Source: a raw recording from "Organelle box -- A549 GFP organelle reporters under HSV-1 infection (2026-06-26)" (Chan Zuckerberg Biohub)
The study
Live human A549 lung adenocarcinoma cells, each well carrying one GFP-tagged organelle marker, were left uninfected or infected with mCherry-tagged herpes simplex virus 1 (HSV-1) at MOI 3 and imaged on a spinning-disk confocal.

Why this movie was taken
It is one field of the uninfected control (well A1; 9 fields with this marker), to set beside 32 infected fields from wells B1 and C1. No virus was added here. Four panels show the same field. Top left: GFP-tagged NPM1, a nucleolus marker, as a maximum projection that may not span the cells' whole depth. Top right: label-free phase, one plane, reconstructed from brightfield. Bottom left: the mCherry channel, one plane, which reports virus in infected wells. Bottom right: Hoechst (DNA), one plane. Scale 0.352 µm per pixel. There are only 7 frames, at 0, 3, 6, 9, 12, 15 and 18 h after virus was added to the infected wells, so cells can move, divide or detach unseen between frames. Fluorescence is shown at fixed contrast with gamma 0.7; the brightest parts can saturate. Bleaching, drift and focus are uncorrected. Fields of one well may overlap and are not independent replicates. The field was not chosen for what it shows and may be uneventful.

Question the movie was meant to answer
Without virus, what do the NPM1 signal, nuclei and cells look like over 18 h, and does anything change?

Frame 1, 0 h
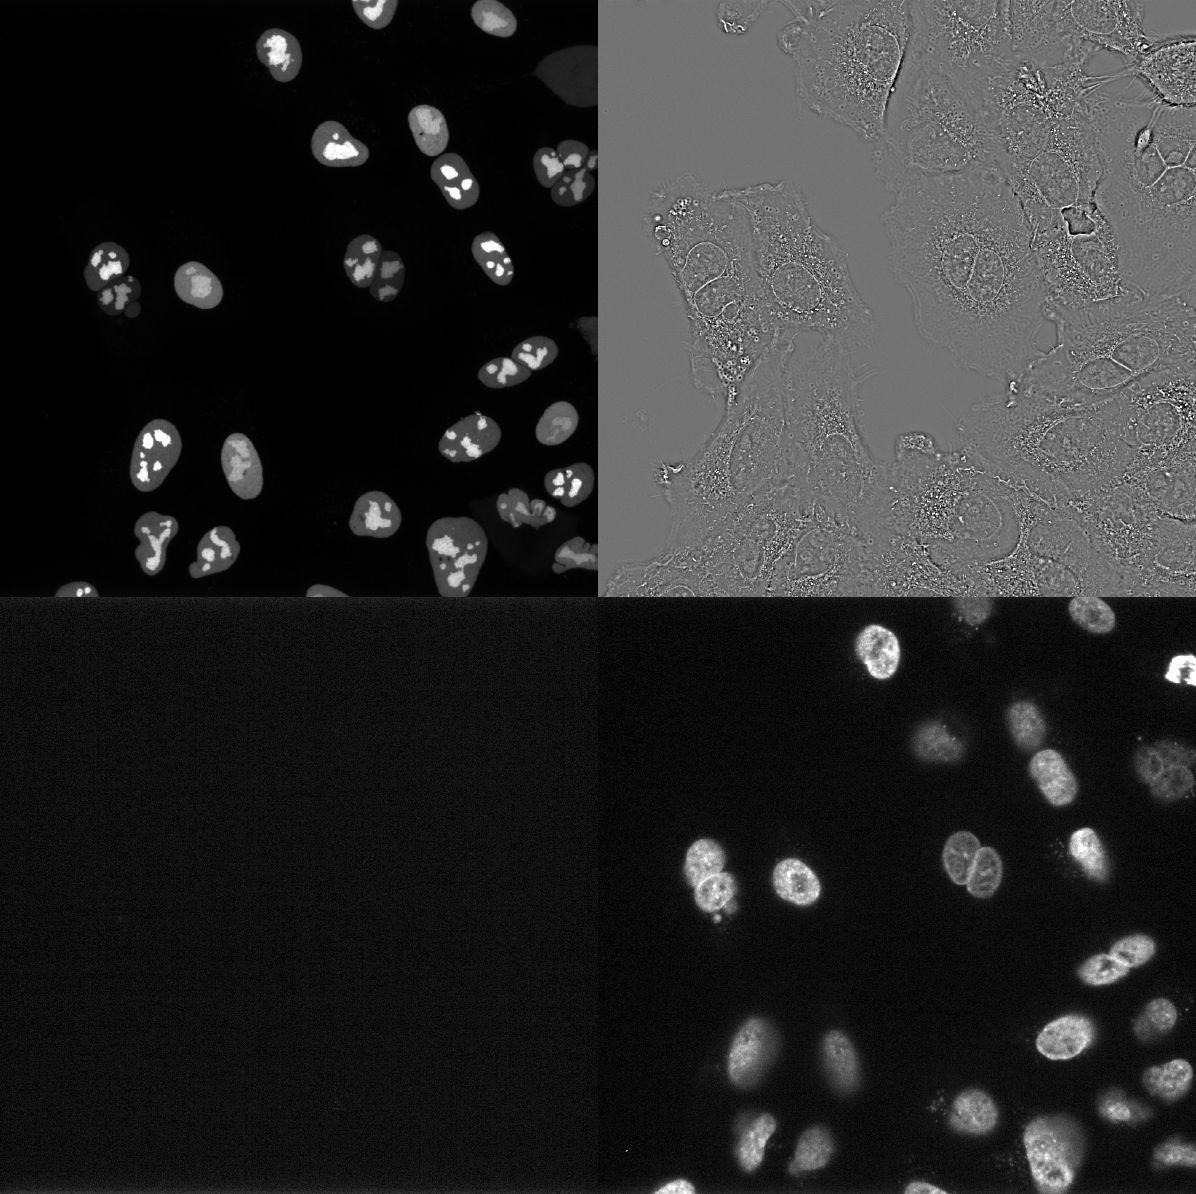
These A549 cells are building ribosomes in their nucleoli, and NPM1-GFP reports the outer granular component, where pre-ribosomal subunits mature. NPM1 pentamers condense there with rRNA and arginine-rich proteins (PMC5827731) while exchanging with a nucleoplasmic pool, so the marker is known to respond to rRNA synthesis, stress and the cell cycle. HSV-1 can redistribute nucleolar proteins including NPM1 (PMC3019417), so this uninfected well shows how much NPM1 varies without virus.

Most cells are in interphase, spread flat in a patchy monolayer with open substrate, and their NPM1 is concentrated in one to several compact or lobed nucleoli above a dimmer nucleoplasm. Cells already differ: in five nuclei the nucleoli are only about twice as bright as a bright nucleoplasmic pool, against four- to eightfold in most others. Their total NPM1 is no higher, so the marker is probably partitioned differently rather than more abundant. Several nuclei lie in touching pairs, some apparently within one cell body, and one pair has a small NPM1-positive body beside it, probably a micronucleus or nuclear bleb. At lower right a lobulated nucleus sits in faint cytoplasmic NPM1. These suggest earlier failed or faulty divisions.

At the upper right edge, a rounded cell has compact, intense Hoechst signal and NPM1 spread through its body without nucleoli, as expected in mitosis, when rRNA transcription stops and nucleoli disassemble. The mCherry channel shows no cellular signal, consistent with no virus.

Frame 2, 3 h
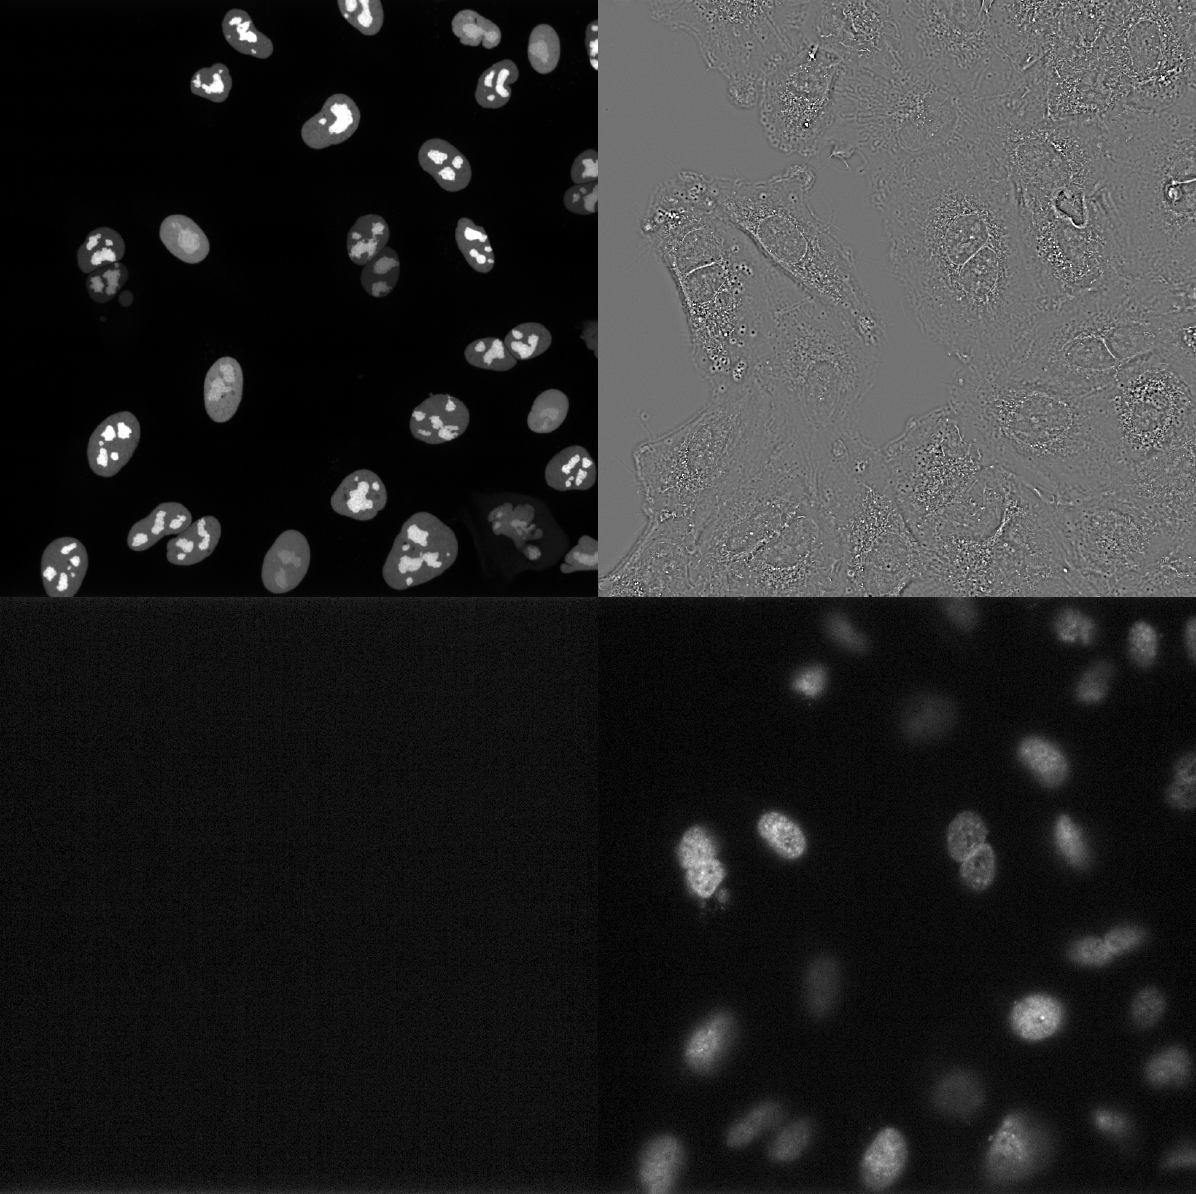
Without virus, these cells keep their nucleoli assembled while they migrate and probably divide. Nuclei move by different amounts, some roughly 10–20 µm relative to neighbours, so this is migration and not just stage drift. Recognisable nuclei keep similar nucleolar patterns, and those with a bright nucleoplasmic NPM1 pool keep it, suggesting a fairly stable cell-to-cell difference.

The rounded cell at the upper right edge is gone. Flat cells with interphase nuclei now occupy that area, but its daughters cannot be identified. Near the top, two smaller nuclei with strong nucleoli lie where one larger nucleus was. Its cell probably divided unseen and rebuilt its nucleoli within 3 h, although one nucleus could have migrated in.

The touching pairs persist, and two lower-left nuclei that were apart at 0 h now touch. The small NPM1- and DNA-positive body now lies apart from its pair, favouring a micronucleus over a bleb. The lobulated nucleus at lower right holds about a quarter less NPM1 than at 0 h, while its cytoplasm holds about twice as much. NPM1 is therefore leaking out of an interphase-like nucleus, which suggests a breached envelope more than slow import after mitosis. Hoechst looks softer, probably from focus.

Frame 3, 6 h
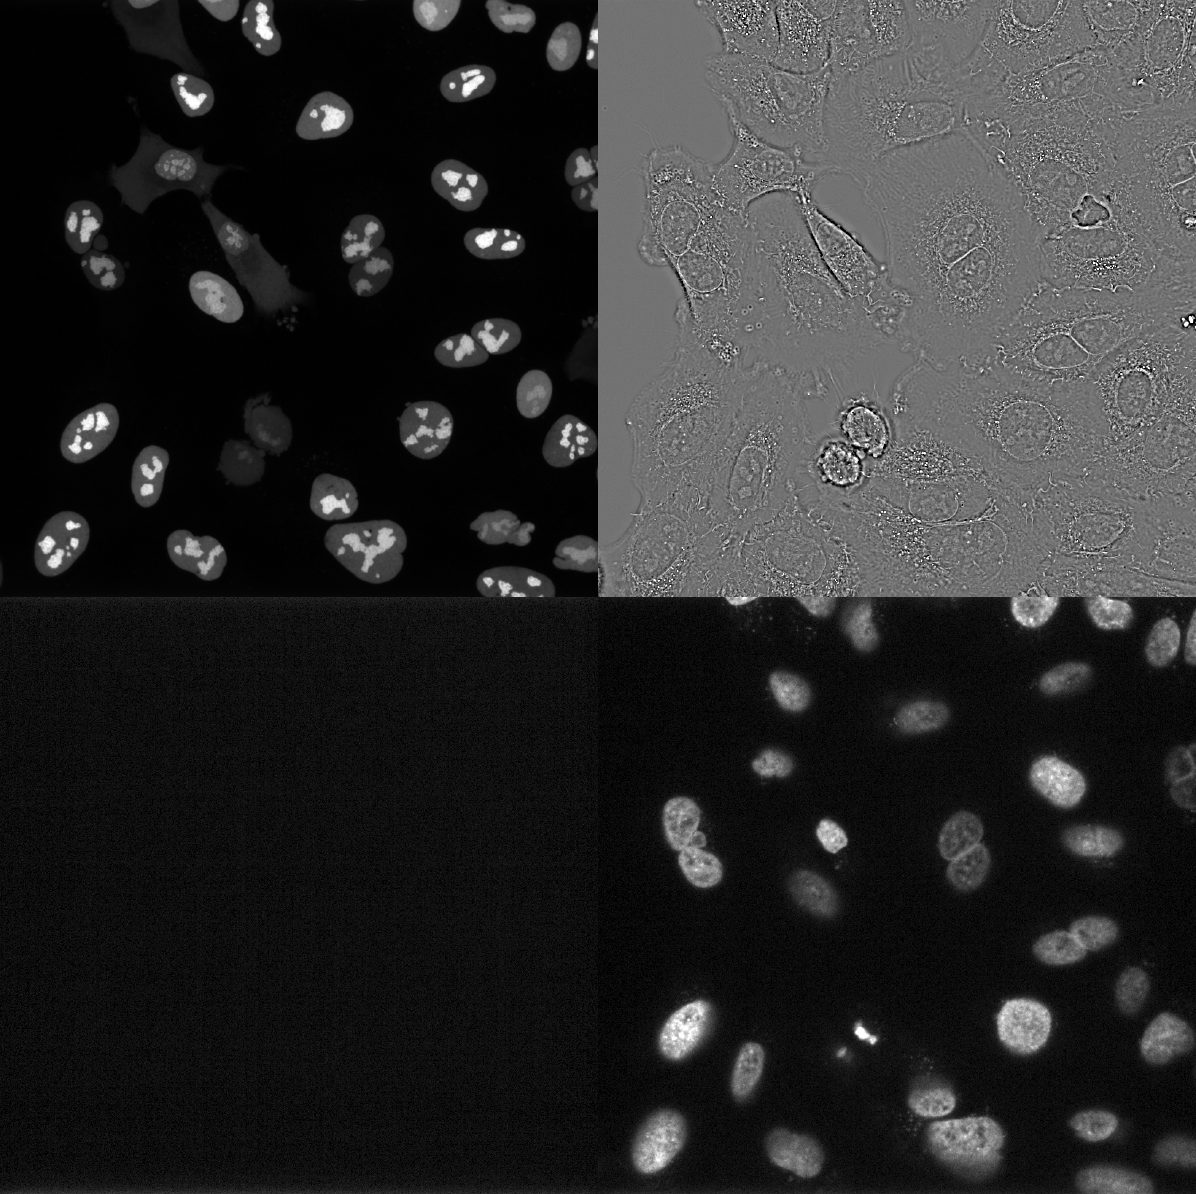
Without virus, cells are dividing and rebuilding their nucleoli. In the lower centre, two touching rounded cells are probably finishing division: NPM1 is dim and spread through both, faintly enriched near the DNA, and one has compact, bright chromosomes. To their upper left, two cells joined at their tips are probably slightly older daughters, with small nuclei, several small nucleoli and NPM1 still in the cytoplasm. A third cell, cut by the top edge, also has NPM1 filling its cytoplasm and may be leaving mitosis too. In other mitotic cells, NPM1 disperses, partly coats chromosomes (PMC4032110), and returns as envelopes reseal and rRNA transcription resumes.

Two nuclei with bright nucleoplasmic NPM1 are no longer recognisable, and may be the mothers. If so, that pattern may sometimes mark approaching mitosis rather than a stable difference, although similar nuclei persist at right.

The lobulated nucleus at lower right has lost its surrounding cytoplasmic NPM1 and regained much of its own. Since the leak grew from 0 to 3 h before clearing, a transient envelope rupture and repair fits better than steady re-import after a faulty mitosis; ruptured nuclei elsewhere can recover in one to a few hours (PMC4962089). The lower-left nuclei, apart at 0 h and touching at 3 h, are apart again, arguing that two cells met and parted. mCherry remains blank.

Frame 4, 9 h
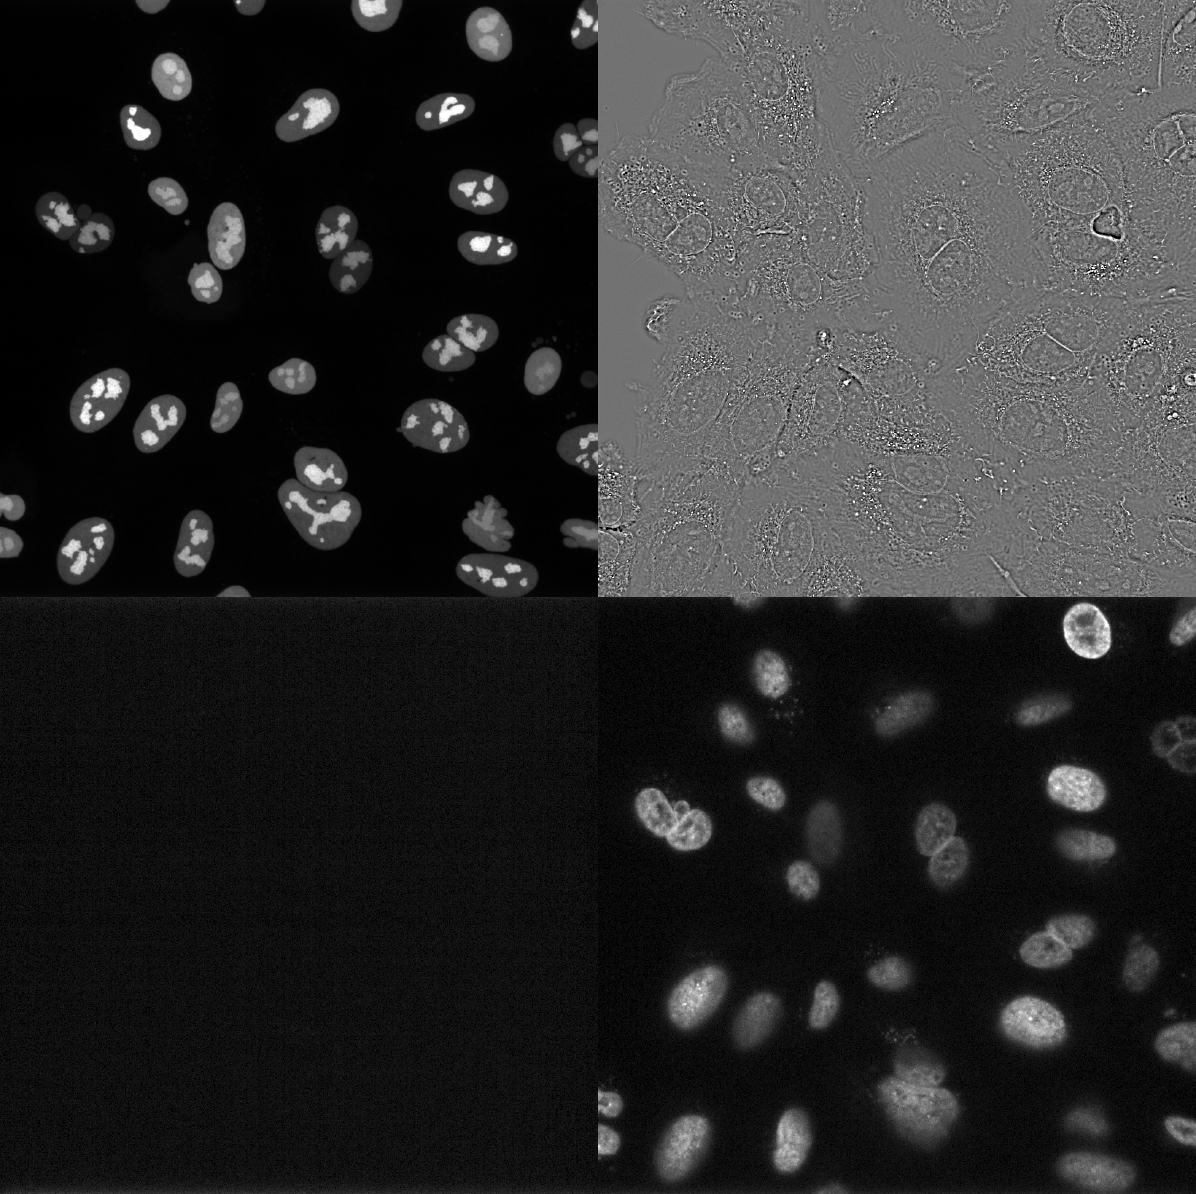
These uninfected cells have completed mitotic exit: NPM1 has moved back into nuclei and nucleoli have re-formed. The two rounded lower-centre cells have probably become two flat cells whose small nuclei each hold several nucleoli. In the older pair, cytoplasmic NPM1 is almost gone, and the many small nucleoli have become fewer and larger. Nuclear import probably drives the first change, and droplet-like fusion around active rRNA genes the second, all within the 3 h gap.

All four likely daughters have a bright nucleoplasmic pool and weakly contrasted nucleoli, so this pattern can follow mitosis, weakening my suggestion that it marks approaching division. It is not specific to early G1, since the larger such nucleus beside the older pair persists undivided.

The lobulated nucleus at lower right is now deeply scalloped, though still without cytoplasmic NPM1; lamina weakness or abnormal chromosome content might explain this. Most other interphase nuclei keep their patterns, and the micronucleus stays beside its pair. mCherry remains blank, so this variation needs no virus.

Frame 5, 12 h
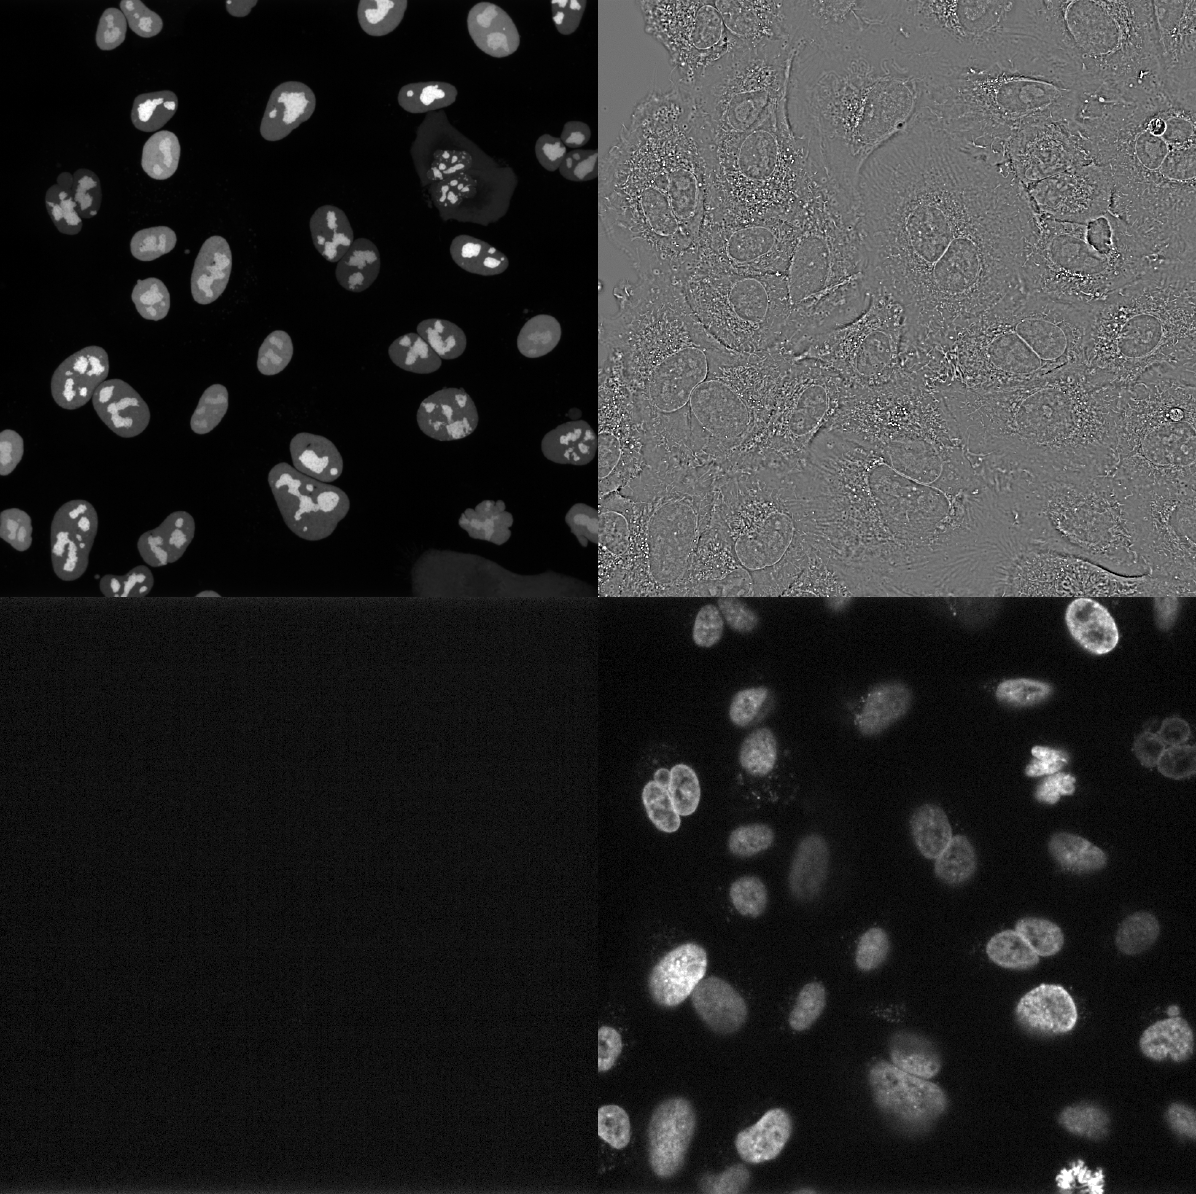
Two more uninfected cells have entered or passed through division, showing opposite ends of the nucleolar cycle. At upper right, a large nucleus with compact nucleoli has probably given two adjacent, lobulated DNA masses. Many small NPM1 bodies are already back in them while the rest of the marker fills the surrounding cytoplasm, so nucleoli are re-forming before import is complete. No clear gap divides the NPM1-filled cytoplasm, but its outline is notched beside the nuclei and a fine line in phase runs between them. A furrow has probably ingressed with the daughters still pressed together, although failed cytokinesis, which could yield another touching pair, is not excluded.

At the lower right edge, a cell with condensed, irregular chromosomes has diffuse NPM1 and no nucleoli, as expected before anaphase. Its likely mother is the elongated nucleus seen there at 9 h. Both likely mothers had bright nucleoli over dim nucleoplasm, further weakening my idea that a bright pool marks approaching mitosis.

The four earlier daughters keep that bright pool, while some nucleoli have become fewer and broader, consistent with fusion. The scalloped nucleus and micronucleus persist, and mCherry remains blank.

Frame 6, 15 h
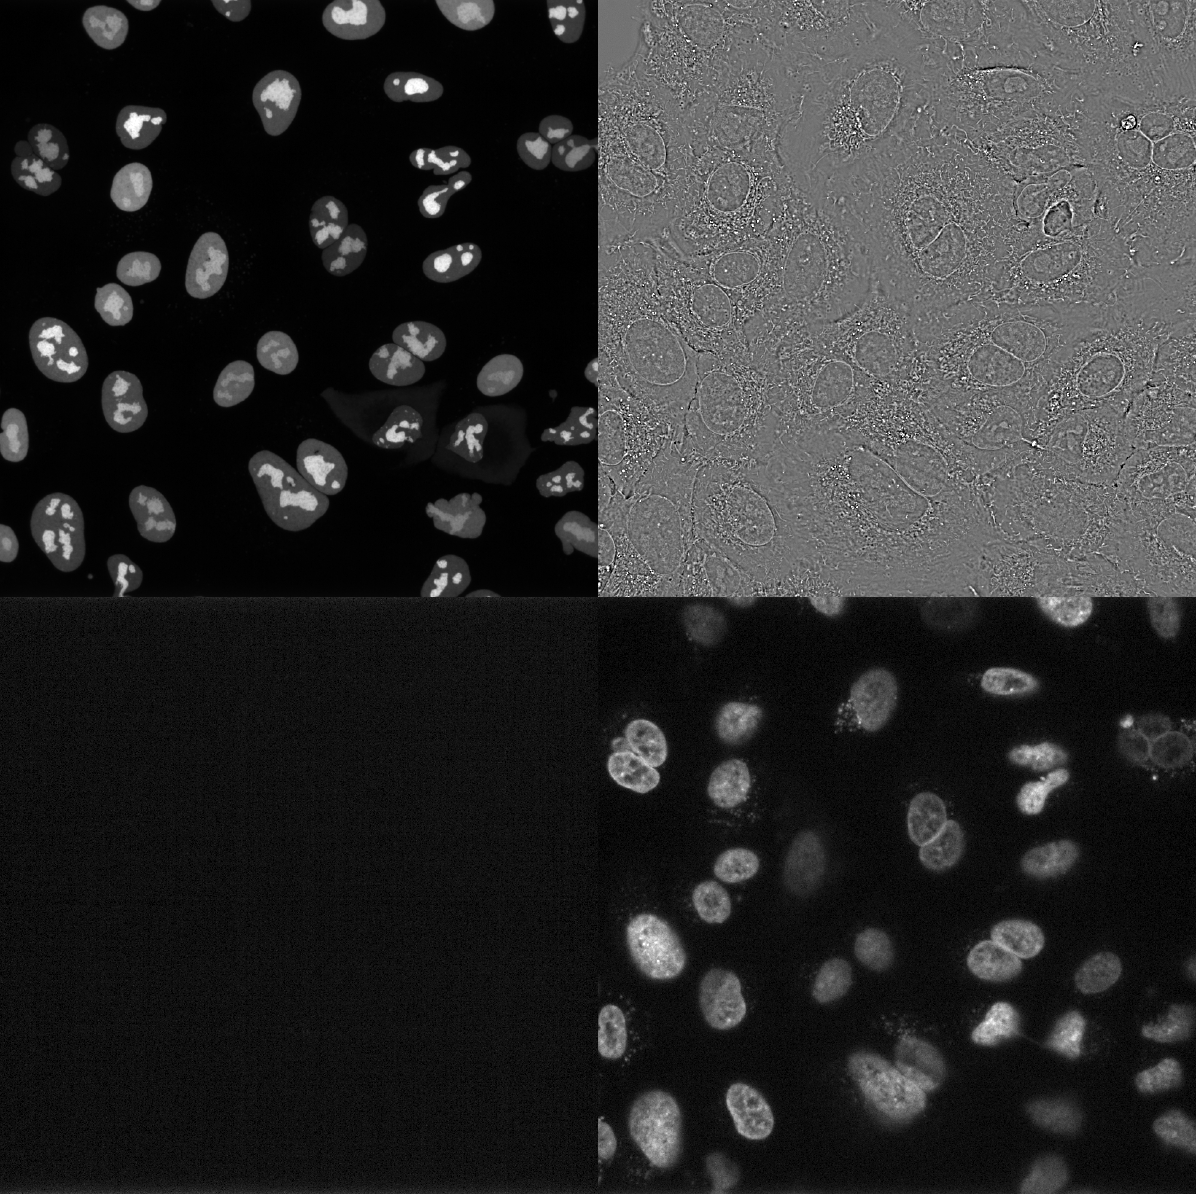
These uninfected cells keep dividing, and one has failed to separate its chromosomes cleanly. The large, Hoechst-bright nucleus right of lower centre has probably given two daughters joined by a thin DNA thread, a chromatin bridge running through the narrow contact between them. Entangled or fused chromosomes could cause it, and such bridges can delay abscission (PMC8699595) or seed micronuclei and misshapen nuclei in other cells. Both daughters already hold bright nucleoli while faint NPM1 remains in the cytoplasm, the same order as in the 12 h pair.

That upper-right pair has now cleared its cytoplasmic NPM1, and its nucleoli have become fewer and larger over dim nucleoplasm, so a bright pool need not follow mitosis. Both nuclei remain distorted, and one is drawn out into a narrow-necked lobe with its own nucleolus, perhaps shaped by chromosomes that lagged in mitosis. At the right edge, two irregular nuclei lie where one was, probably another division. The condensed chromosomes at the lower edge are gone; a nearby interphase nucleus may be a daughter.

The scalloped nucleus persists, and mCherry remains blank.

